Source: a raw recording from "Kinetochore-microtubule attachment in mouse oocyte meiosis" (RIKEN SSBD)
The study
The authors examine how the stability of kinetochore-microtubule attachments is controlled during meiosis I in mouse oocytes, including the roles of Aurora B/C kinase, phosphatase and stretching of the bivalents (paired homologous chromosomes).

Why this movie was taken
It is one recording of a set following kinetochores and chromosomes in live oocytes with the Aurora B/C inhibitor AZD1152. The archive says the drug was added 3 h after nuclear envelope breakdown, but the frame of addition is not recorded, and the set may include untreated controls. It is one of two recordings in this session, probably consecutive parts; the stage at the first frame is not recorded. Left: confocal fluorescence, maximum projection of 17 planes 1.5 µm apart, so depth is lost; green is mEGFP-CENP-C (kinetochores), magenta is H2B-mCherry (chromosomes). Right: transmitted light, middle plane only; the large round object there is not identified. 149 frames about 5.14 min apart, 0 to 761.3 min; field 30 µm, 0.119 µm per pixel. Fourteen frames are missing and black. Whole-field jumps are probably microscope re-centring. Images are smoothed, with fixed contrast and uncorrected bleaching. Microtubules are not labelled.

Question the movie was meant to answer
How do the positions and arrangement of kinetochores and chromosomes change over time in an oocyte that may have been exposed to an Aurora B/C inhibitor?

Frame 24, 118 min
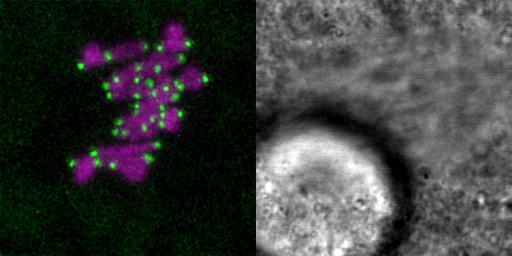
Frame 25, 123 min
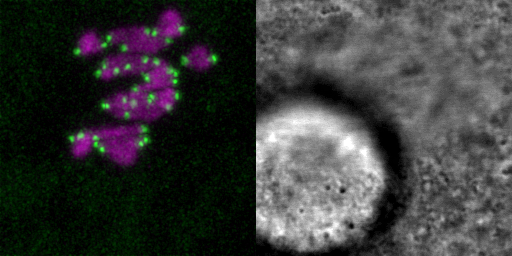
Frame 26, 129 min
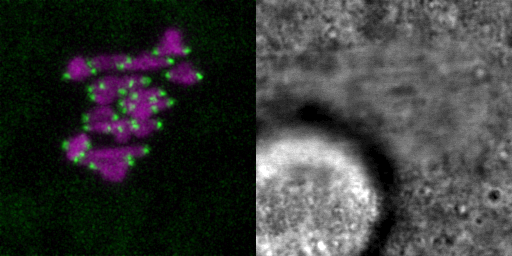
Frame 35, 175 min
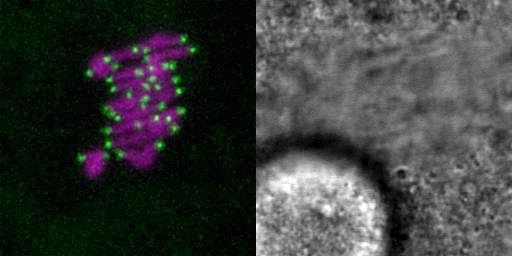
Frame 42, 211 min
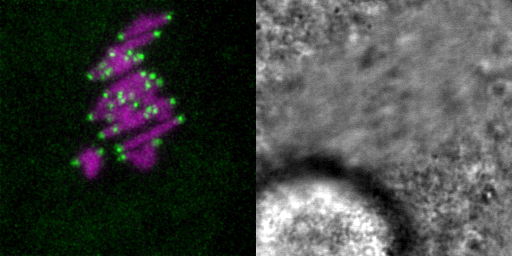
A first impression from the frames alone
Bivalents make long off-centre excursions while keeping their kinetochore spacing. Seen: individual bivalents leave the band by several micrometres, some return, and their CENP-C foci stay about 3 to 3.5 µm apart along the shared axis. Established: foci at this separation imply opposing pulls. Inference: being stretched and being centred are separable, so stable end-on attachment may persist while the centring force is weak. That bears on a study of stretch, phosphatase and Aurora B/C, but exposure here is unknown.

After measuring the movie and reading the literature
Chromosome pairs stray off-centre but stay stretched
In one mouse egg, five of five tracked outer chromosome pairs appeared several micrometres off the middle in a flattened image while their two attachment points stayed about as far apart as before, but only one clearly went out and came back, the movement was largely shared, and depth and microtubules were not seen.

What cannot be tested comes first: the movie is a maximum projection without microtubules, drug exposure is unknown, and 0 of 3 other movies reach this stage. True displacement, end-on attachment and any Aurora B/C effect stay open.

In meiosis I, about 40 CENP-C foci mark 20 bivalents. Most form a band; several round ones lie outside it from frame 1, earlier than first reported. I tracked five. In 74 of 90 track-frames they lie more than 3 µm from the band line. In 5 of 5, projected spacing does not fall with distance; in E it rises. Mean spacings are 2.8-3.5 µm. Isolated bivalents in the earlier movies have late-period medians near 2 µm, against 3.4 here in frames 17-31. So the outer bivalents are stretched, though less than much of the band.

'Some return' rests on one clear case in five. C was 8.6 µm out at frame 5, 2.8 at 14, 7.5 at 21 and 3.7 at 24. Near the band its inner focus is crowded. My tracker also favoured constant spacing: without that term 66 of 84 steps were unchanged and four became 1.2-1.7 µm shorter. A tracking-free measurement of isolated bivalents agrees with the main value (n=17). Thin inner rods protrude too, but their spacing is longer and seems to vary.

The movement is mostly shared: one mode holds 79-85% of the mean-removed axial variance. Could projection create this? A plate tilting in depth would also give shared motion. For a 15 µm plate it should cut spacing by about a third; C, D and E instead rose 2-9%, while F fell 9%. During the earlier convergence spacing hardly changed either. Foreshortening is detectable: end-on, spacing falls to about 1 µm. Tilt alone is therefore disfavoured, but a larger plate or compensating stretch leaves it possible at about 25%.

The reading I keep, at about 50%, is an oblique, shifting plate whose outer bivalents remain bioriented and move along the axis largely together. Biorientation and opposing pulls are inferred; weak centring is untested.

The abstract does not mention this, and the full paper was not accessible. The nearest opened paper, PMC3816256, already describes low-amplitude oscillation of bioriented bivalents. What remains is modest: unchanged or increased projected spacing during large apparent offsets, in five bivalents of one oocyte.

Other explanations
1. Rigid tilt of a flat plate in depth. FOR: motion is mostly shared; the spindle later turns end-on; one bivalent (F) shortened to 0.91; a free-depth tilt fit cut residuals from about 5.5 to 0.66 µm, largely by absorbing constant offsets. AGAINST: for axial C-E separation going from 6.8 to 12.3 µm, a 15 µm plate must shorten spacing to 0.64; measured ratios C 1.02, D 1.07, E 1.09, F 0.91, all matched pairs 3.98 to 4.09 µm. In the earlier convergence (frames 4-8 to 14-18), where tilt predicts lengthening, C went 3.30 to 3.38 and E 2.71 to 2.74. C's near-band foci are uncertain, so D and E carry more weight. Positive control: end-on, isolated spacing has a median of 1.02 µm. A 20-25 µm depth separation predicts only 0.84-0.90, and extra stretch could compensate. Sole or main cause about 25%; contribution likely.
2. Mainly independent excursions with weak centring (first reader). FOR: about 0.55 µm rms individual residue; C-B axial difference varies from -3.8 to -1.3 µm; rods protrude and rejoin. AGAINST: 79-85% of the motion is one mode; 1 of 5 round bivalents clearly goes and returns. About 15%.
3. Attachment to one pole, or merotely. FOR: round bivalents are less stretched than much of the band. AGAINST: above baseline and aligned with the axis. About 8%; merotely with retained stretch cannot be excluded.
4. Drift, noise or missing frames as the whole effect. Relative positions are immune to field jumps; black frames were dropped. About 2%.
5. AZD1152 effect: cannot tell, no probability given.

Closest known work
Nearest opened: PMC3816256 (passages), mouse oocytes, Sgol2. It states that bioriented chromosomes oscillate around the metaphase plate with low amplitude, and studies bivalent stretching and congression. Same: stretched bioriented bivalents move about the plate. Left as new: in one oocyte, five round bivalents whose projected spacing does not fall while the apparent offset is several µm, and mostly shared motion.
PMC12457643 (passages), Kif11 in mouse oocytes; cites Takenouchi et al. 2024 (not found, not opened) for stronger oscillation in the inner spindle, earlier stretching of inward-moving chromosomes and larger centromere-to-kinetochore distances inside. Same: outer bivalents less stretched. Differs: here outer ones are displaced too.
PMC7363986 (passages), vitrified oocytes; summarises the source paper, AZD at 3 h. No excursions in the passages read.
PMC3898714 (passages), cites that the first meiotic division is unaffected by misaligned bivalents. Differs: no spacing off the plate in the passages read.

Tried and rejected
Phase correlation failed on an argument, replaced by cross-correlation. Wrong track parts were excluded after looking at overlays (A and B before 17-18, C after 22 and some earlier frames, D before 13 and after 31, E 25-34 and after 46, F after 25); this selection by eye could favour clean, constant spacings. Band pairing is unreliable in detail. The free-depth tilt fit ran to extreme depths for C-F and was not used to decide. Removing the spacing term from tracking changed 18 of 84 steps, 4 by more than 1 µm. Offsets from the median of all foci mix in the slant of the band; offsets from a fitted line are preferred. All ten searches used.

